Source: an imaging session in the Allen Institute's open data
# Noradrenaline axons in motor cortex burst as a mouse starts to lick and fall back once it drinks

A thirsty mouse waits while a water spout creeps towards it. It begins to lick a little too early, gets nothing for a moment, and then drinks. To the noradrenaline axons running through its motor cortex, these two kinds of licking are quite different. The axons become active just before the tongue first touches the spout, and they stay active while the licks are dry. About a second after water arrives they are back at the level they hold when the mouse is still, although the tongue keeps going.

The session was meant to teach the mouse to control a single cortical neuron, and a success rate of 141 in 142 trials suggests that it did. Yet the neuron grew less active. Over the same 23 minutes, the axons' first-lick burst doubled as the mouse began to start more abruptly. This recording therefore says little about how noradrenaline teaches a circuit, and a good deal about which movements engage it.

## The circuit and the experiment

The locus coeruleus is a small brainstem nucleus that supplies the cortex with noradrenaline through long, thin, branching axons. Other work shows that these axons follow arousal and movement (Collins and colleagues, eLife, 2023), and that the neurons projecting to cortex can signal rewards that differ from expectation (Su and colleagues, Nature, 2026). Either message could help motor cortex learn, the first by marking when the animal acts and the second by marking when the action works.

Here the axons and the neurons around them were watched together in one seven-month-old female mouse. A virus injected at the locus coeruleus put a green calcium indicator, jGCaMP8s, into noradrenergic axons. Cortical neurons, presumably mostly excitatory, carried a red one, jRGECO1a. The field was half a millimetre wide and 197 µm deep, in layer 2/3 of primary motor cortex. It held 286 active neurons and 39 measurable stretches of axon, which may come from far fewer parent cells.

One "conditioned" neuron controlled the spout. Each trial began with the spout withdrawing and a tone. The spout then advanced whenever that neuron's fluorescence exceeded a threshold. If it completed its journey within ten seconds, the next lick released water, and the trial ended once the neuron fell quiet. The tongue could reach the spout before the journey ended, so 122 of the 141 rewarded trials began with dry licks. The delay from first lick to water had a median of 0.6 seconds and ranged from nothing to several seconds. That variation separates the action from its outcome.

Percentages below are changes in fluorescence, usually from the average level during the wait before licking. Those for axons are diluted by surrounding tissue. Pupil and body were not filmed. Apart from licks, the only witness to movement is the slight shifting of the brain under the microscope.

## 1. Separate axons carry largely one signal

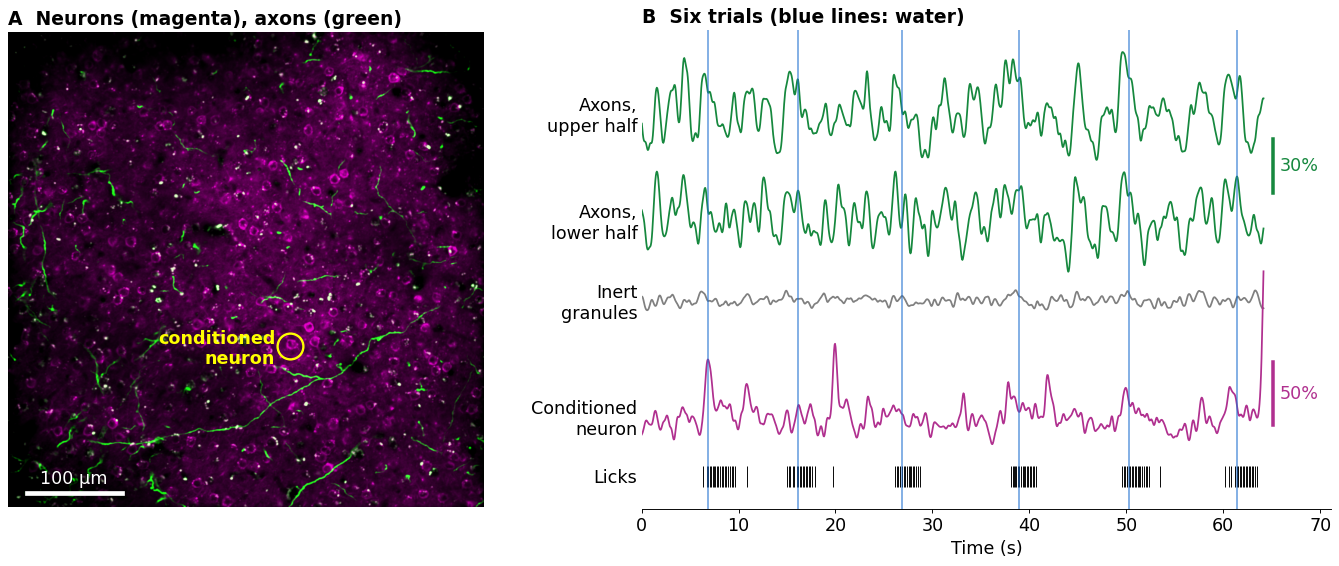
The axons cross the field as sparse green threads among the neurons (panel A). Their activity rises and falls every second or two, and it does so together (panel B). Axons in the two halves of the field had a correlation of 0.80. They were just as alike, at 0.82, while the mouse was only waiting, so the task did not impose the agreement. Inert, naturally fluorescent granules in the same tissue stayed nearly flat. They serve throughout as a gauge of what movement and blood flow do to the light.

Trial starts, licks and water together predicted only 18% of the axons' variation on held-out trials. Brain movement predicted about twice as much. During waits the axons rose with small shifts of the brain (correlation 0.41). Three of their strongest sustained episodes, each lasting four to five seconds, came during some of the most violent shaking of the session, when the mouse was probably struggling. One fell in the only failed trial, and another in a trial where the mouse left its water uncollected for four seconds. In both, the axons brightened by about 25% while the granules dimmed by about 4%.

This matches the widely shared, movement-related signal that Collins and colleagues described. Common input to locus coeruleus neurons would produce it, as would a few neurons branching throughout the field. Either way, neighbouring cortical cells probably receive much the same noradrenergic message.

## 2. The axons burst at the first lick, wet or dry, and at other movements

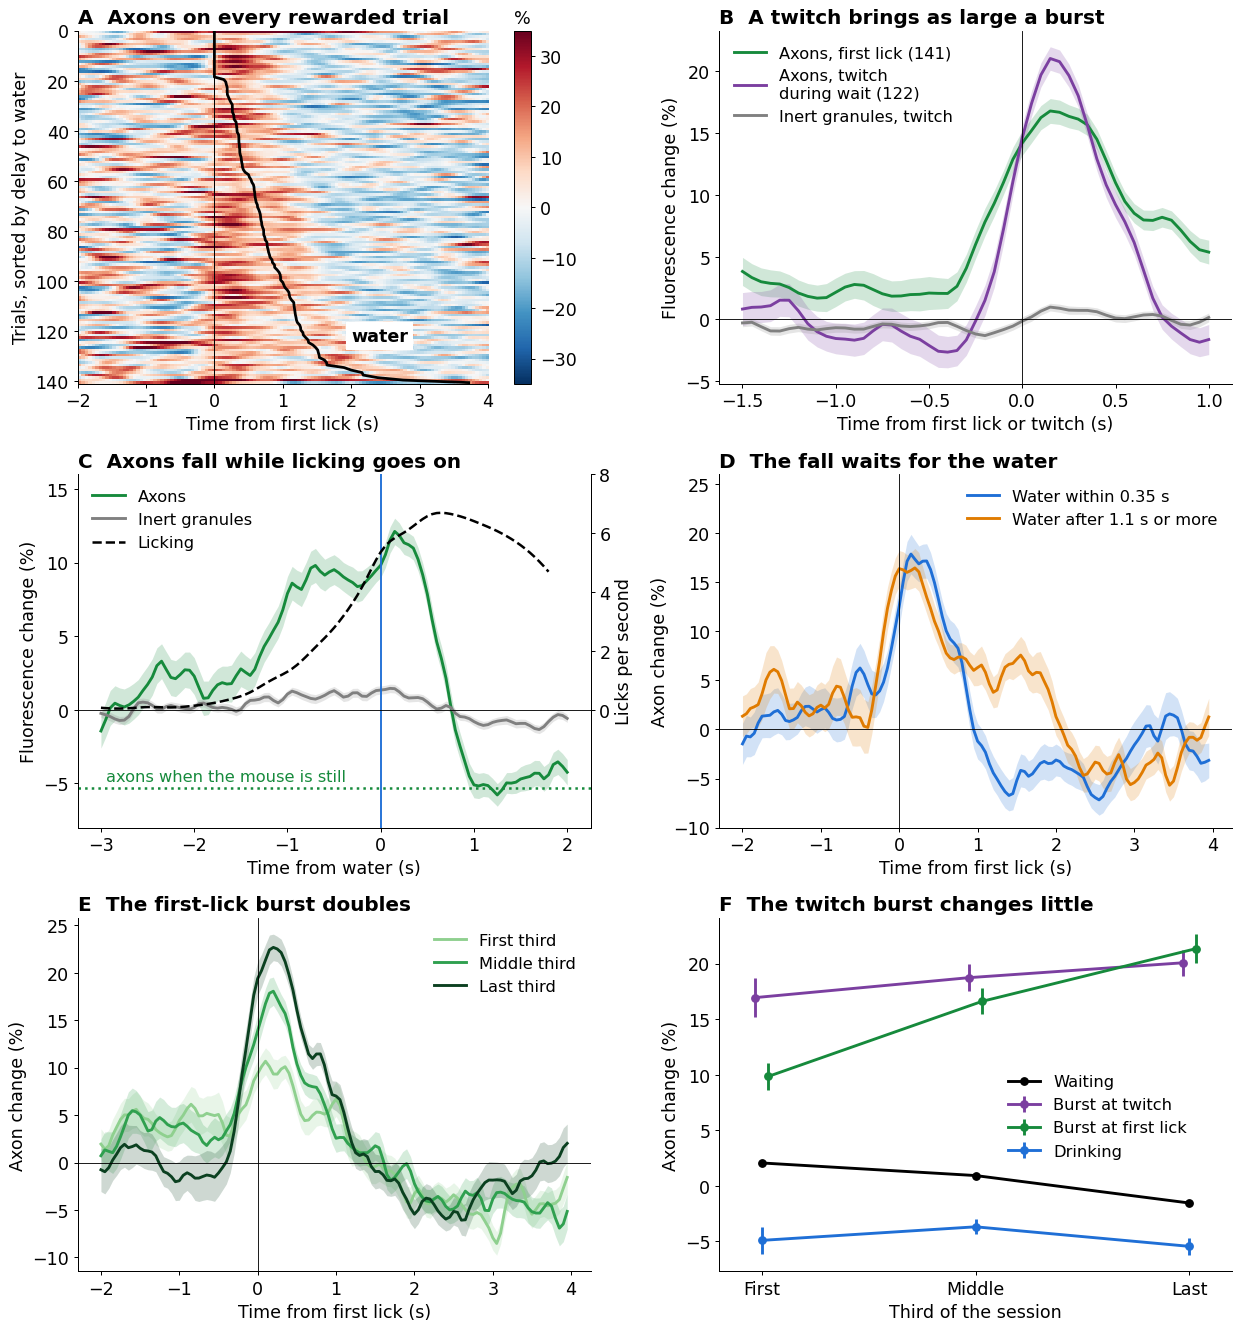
In the 0.4 seconds after the first lick, the axons stood 15% above their waiting level. They were above that level on 138 of 141 trials (panel A). Of the 13 stretches bright enough to judge alone, 11 joined in. The rise was half complete 0.1 to 0.2 seconds before the tongue made contact, at about the time the brain began to shift. Touching the spout with the tongue therefore cannot be what starts it.

Nor does the burst need water. It was 16% on the 83 trials where water was still more than half a second away, against about 20% on the 19 where the first lick was rewarded. When water followed a run of dry licks, it added only 2.3 ± 1.2%, which is not distinguishable from nothing. The start of the trial, with its tone, gave an equally doubtful 2.2 ± 1.2%.

The burst is not special to licking the spout. About 16 times a minute during waits, the brain jerked by roughly a micrometre with no lick recorded. These twitches brought a burst of 19%, at least as large as the first lick's, while the granules changed by less than 1% (panel B).

Optical artefacts explain only a minor share. The granules brightened by 1.8% at the first lick. Removing everything that brain movement and the granules could predict, which also removes real activity tied to movement, still left a burst of 8%.

The likely source is a drive to the locus coeruleus that accompanies the launch of a movement, although the sight or whisker touch of the nearing spout could contribute. The axons need not ignore reward altogether. One of the 13 stretches seemed to answer the water, with a further rise of more than 10%. Water was also almost certain here, so a signal for unexpected reward would have had little to report.

## 3. Drinking returns the axons to their quiet level

Between one and two seconds after water, the axons lay 4.7% below their waiting level. The mouse was then licking more than five times a second (panel C), compared with about four contacts a second during dry licking. The dip appeared on 122 trials and in 10 of the 13 stretches. The granules also dimmed, by 1.2%, so about a quarter of it may be optical.

The fall is timed by the water. Whether the mouse had been licking dry for no time at all or for 1.4 seconds, the signal crossed below the waiting level 0.7 to 0.9 seconds after delivery. Panel D shows the consequence. About 1.3 seconds into a bout of licking, the axons were 5% below the waiting level if water had come early and 6% above it if water came late. A burst that simply ran its course could not do this.

The dip is no deeper than stillness, however. The waiting level is an average that includes twitches, and in the stiller half of the waiting time the axons also lay 5% below it (dotted line in panel C). Fast, rhythmic drinking thus leaves them about as quiet as keeping still does.

Recordings from the nucleus itself have shown activation as mice approach food and suppression as they eat (Sciolino and colleagues, Science Advances, 2022). This session shows a similar sequence for water, in the axons that reach motor cortex, and within a single bout of licking. The simplest reading is that water ends the excitation that goes with seeking. Consumption may also recruit inhibition of the locus coeruleus, but nothing here requires it.

## 4. The first-lick burst doubles as the start becomes more abrupt

The first-lick burst was 10% in the first third of trials, 17% in the middle third and 21% in the last (panel E). The waiting level sank by about 4% meanwhile, so that against neighbouring waits the burst tripled, from 8% to 23%. It grew in all 11 stretches that had one. The level during drinking stayed put, and the granules' response shrank from 2.4% to 1.3%, so a change in the optics is an unlikely cause. Cortical neurons active at the same moment grew less, by about half, and had levelled off by the middle third.

The movement changed too. The brain's shift at the first lick grew from 0.2 to 1.0 µm. A jerk as sharp as a twitch accompanied 9 of the first 47 starts and 34 of the last 47, and sharper starts brought larger bursts even after allowing for time in the session (rank correlation 0.30). The burst at twitches changed little, from 17% to 20% (panel F), so the axons could burst strongly from the outset. Measured movement accounts for between a quarter and a half of the growth.

In the feeding study, the approach response disappeared as mice became sated. This mouse showed little sign of satiety, with licks in the two seconds after water falling only from 12 to 11. Its median wait before licking lengthened, though, from 3.9 to 6.1 seconds. In monkeys, locus coeruleus neurons fire more around actions that bring no immediate reward, which has been read as a signal of cost (Bouret, Ravel and Richmond, Frontiers in Behavioral Neuroscience, 2012). My guess is that the growing burst reflects a more forceful start after a longer wait. Time, water drunk, waiting and vigour all changed together, so this session cannot choose among them.

## 5. Cortical neurons separate the attempt, the water and the drinking

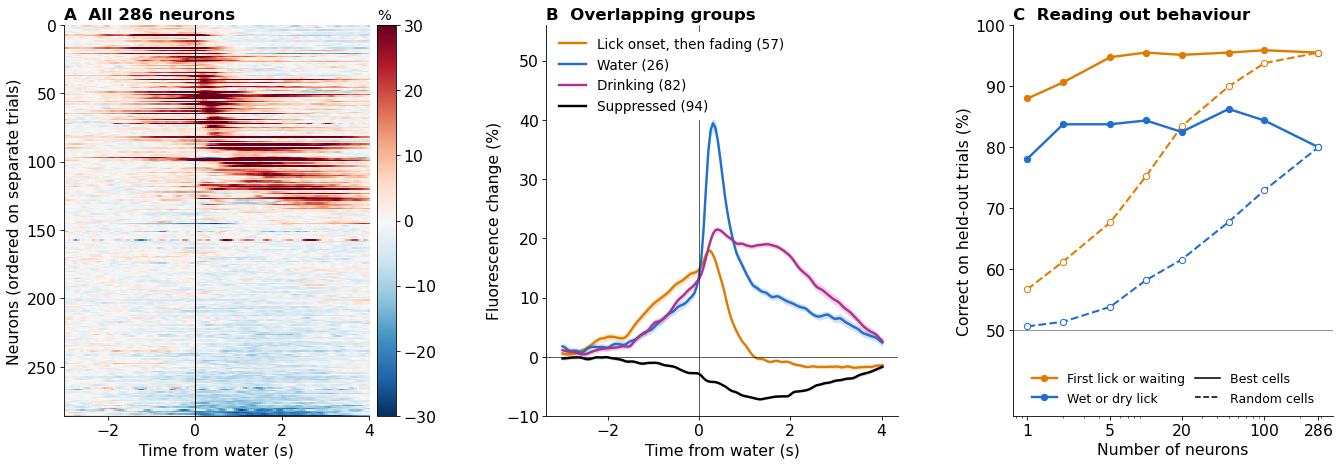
Where the axons offer roughly one signal, the neurons offer a sequence (panels A and B). Ninety of the 286 (31%) were excited at the first dry lick. Of these, 57 had lost more than half of that response by the time the mouse was drinking, much as the axons did. Eighty-two neurons (29%) were excited during drinking, typically by 11%. The groups overlapped, with at least half of the drinking cells excited at both times, and they were intermingled without clear clusters. Only a handful of neurons were excited by the start of the trial.

A smaller set of 26 neurons (9%), most of them also drinking cells, responded sharply to the lick that brought water, over and above their response to a dry lick. They reached half their peak a median of 0.16 seconds after the valve opened. On ten trials in which the mouse was slow to collect, they ignored the spout's arrival and then rose by 41% at the water. They may sense the drop, the click of the valve, or the change in tongue movement that follows. Whichever it is, this patch of cortex registers the outcome about half a second before its noradrenergic signal falls below the waiting level.

Dimming was as common as excitation, but shallower. During drinking, 94 neurons (33%) dimmed, typically by 6%, and only ten by more than 10%. Part of this is probably optical, since inert green fluorescence at the same spots dimmed by up to half as much. Local inhibition recruited by the drinking cells could explain the rest, as could the loss of input that was present during the wait. The pattern of excited and dimmed cells was stable, correlating at 0.89 between the first and last thirds of the session.

A few neurons are enough to read out these events (panel C). On held-out trials, the best single neuron told a first lick from waiting 88% of the time, and the best five reached 95%, as good as the whole population. Fifty randomly chosen cells reached 90%. That question is easy, since brain movement and the granules alone gave 80%. Telling a wet lick from a dry one within about a quarter of a second is harder. The best two neurons managed 84%, while twenty random cells managed 62%. The axons (56%) and the movement signals (59%) stayed within the range of shuffled trials. Prompt news of the outcome is concentrated in a few cortical cells.

## 6. The axons keep company with the neurons that start the action

Even during waits, with no licks at the spout, the axons rose and fell with the first-lick neurons. The correlation with that group's average was 0.46, against almost none for neurons excited only by drinking. It remained 0.31 after allowing for brain movement, the granules and the diffuse glow of surrounding tissue.

With the same allowances, 57 individual neurons rose with the axons and 42 fell. The more strongly a neuron responded at the first lick, the more closely it tended to follow the axons during waits (rank correlation 0.59).

The simplest explanation is a common cause. Twitches engaged both the axons and the first-lick neurons, although the neurons were choosier, giving only a quarter of their response to a lick. The coincidence could still matter. If noradrenaline favours plasticity in cells that are active when it arrives, then in this circuit it would favour those that begin an action over those that carry on the drinking.

## 7. The conditioned neuron earned rewards without increasing its activity

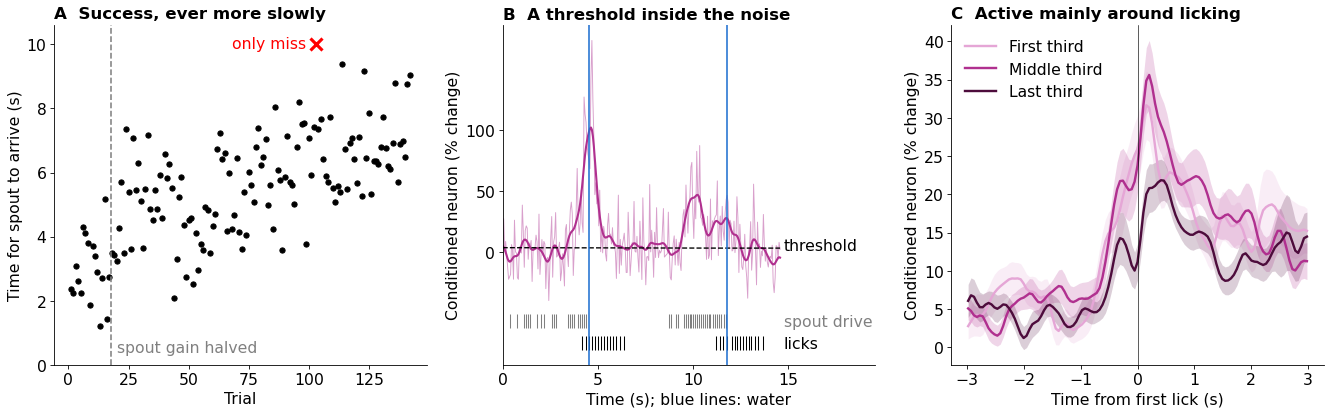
In other mice performing this task, the conditioned neuron becomes more active within minutes, and more so than its neighbours (Daie and colleagues, bioRxiv preprint, 2026). This one did not. Its large calcium transients, rises of more than 35%, fell from 11.5 a minute in the first third of the session to 7.1 in the last, partly because longer waits left fewer bouts of licking per minute. From the first thirty trials to the last thirty, its activity declined more than that of 89% of the neurons, while the population average changed little.

The spout took a median of 2.7 seconds to arrive over the first 17 trials (panel A). Its gain was then halved, and the time doubled to 5.4 seconds. A recovery to 4.5 seconds around trials 43 to 67 might have been learning, but it was within chance. By the last 25 trials the journey took nearly 7 seconds. The cell's baseline had dimmed by 6%, possibly from drift in focus, and against a fixed threshold that is enough to explain most of this later slowing.

The mouse probably kept succeeding because the threshold lay only a few per cent above the cell's baseline, while the measurement flickered by 17% from one image to the next (panel B). Noise alone would have crossed the threshold 38% of the time during waits, and the real signal crossed it 44% of the time. On 53 rewarded trials the spout arrived without any large transient. The cell's real activity did help, as trials with a transient were about 0.8 seconds quicker.

During the task, that activity came mainly with licking (panel C). The neuron produced 16 transients a minute during licking and only 2.4 during waits, although it had produced 12.5 a minute in a short rest before the task. Some of the link is built in, because its firing brings the spout within reach. But it also stayed 11% above its waiting level during drinking, when firing could gain nothing. It was not reliably coupled to the axons during waits (correlation 0.04), and stronger axon activity around one reward predicted neither more activity in this cell nor a faster spout on the next trial.

A likely reading is that the mouse had little reason to change. Waiting was enough to bring the spout close, and starting to lick engaged the neuron for the last stretch.

## What this adds up to

In this one mouse, noradrenergic input to motor cortex rose with abrupt movements, stayed up through dry licking and returned to its quiet level during drinking. The identity of each moment, whether attempt, water or drinking, was carried by overlapping sets of cortical neurons. The recording measures calcium in axons and not the release or effect of noradrenaline, so any role in plasticity remains a guess. It does show that a noradrenergic burst can coincide with a rewarded neuron's activity, trial after trial, without that neuron becoming more active, at least when reward asks little of it.

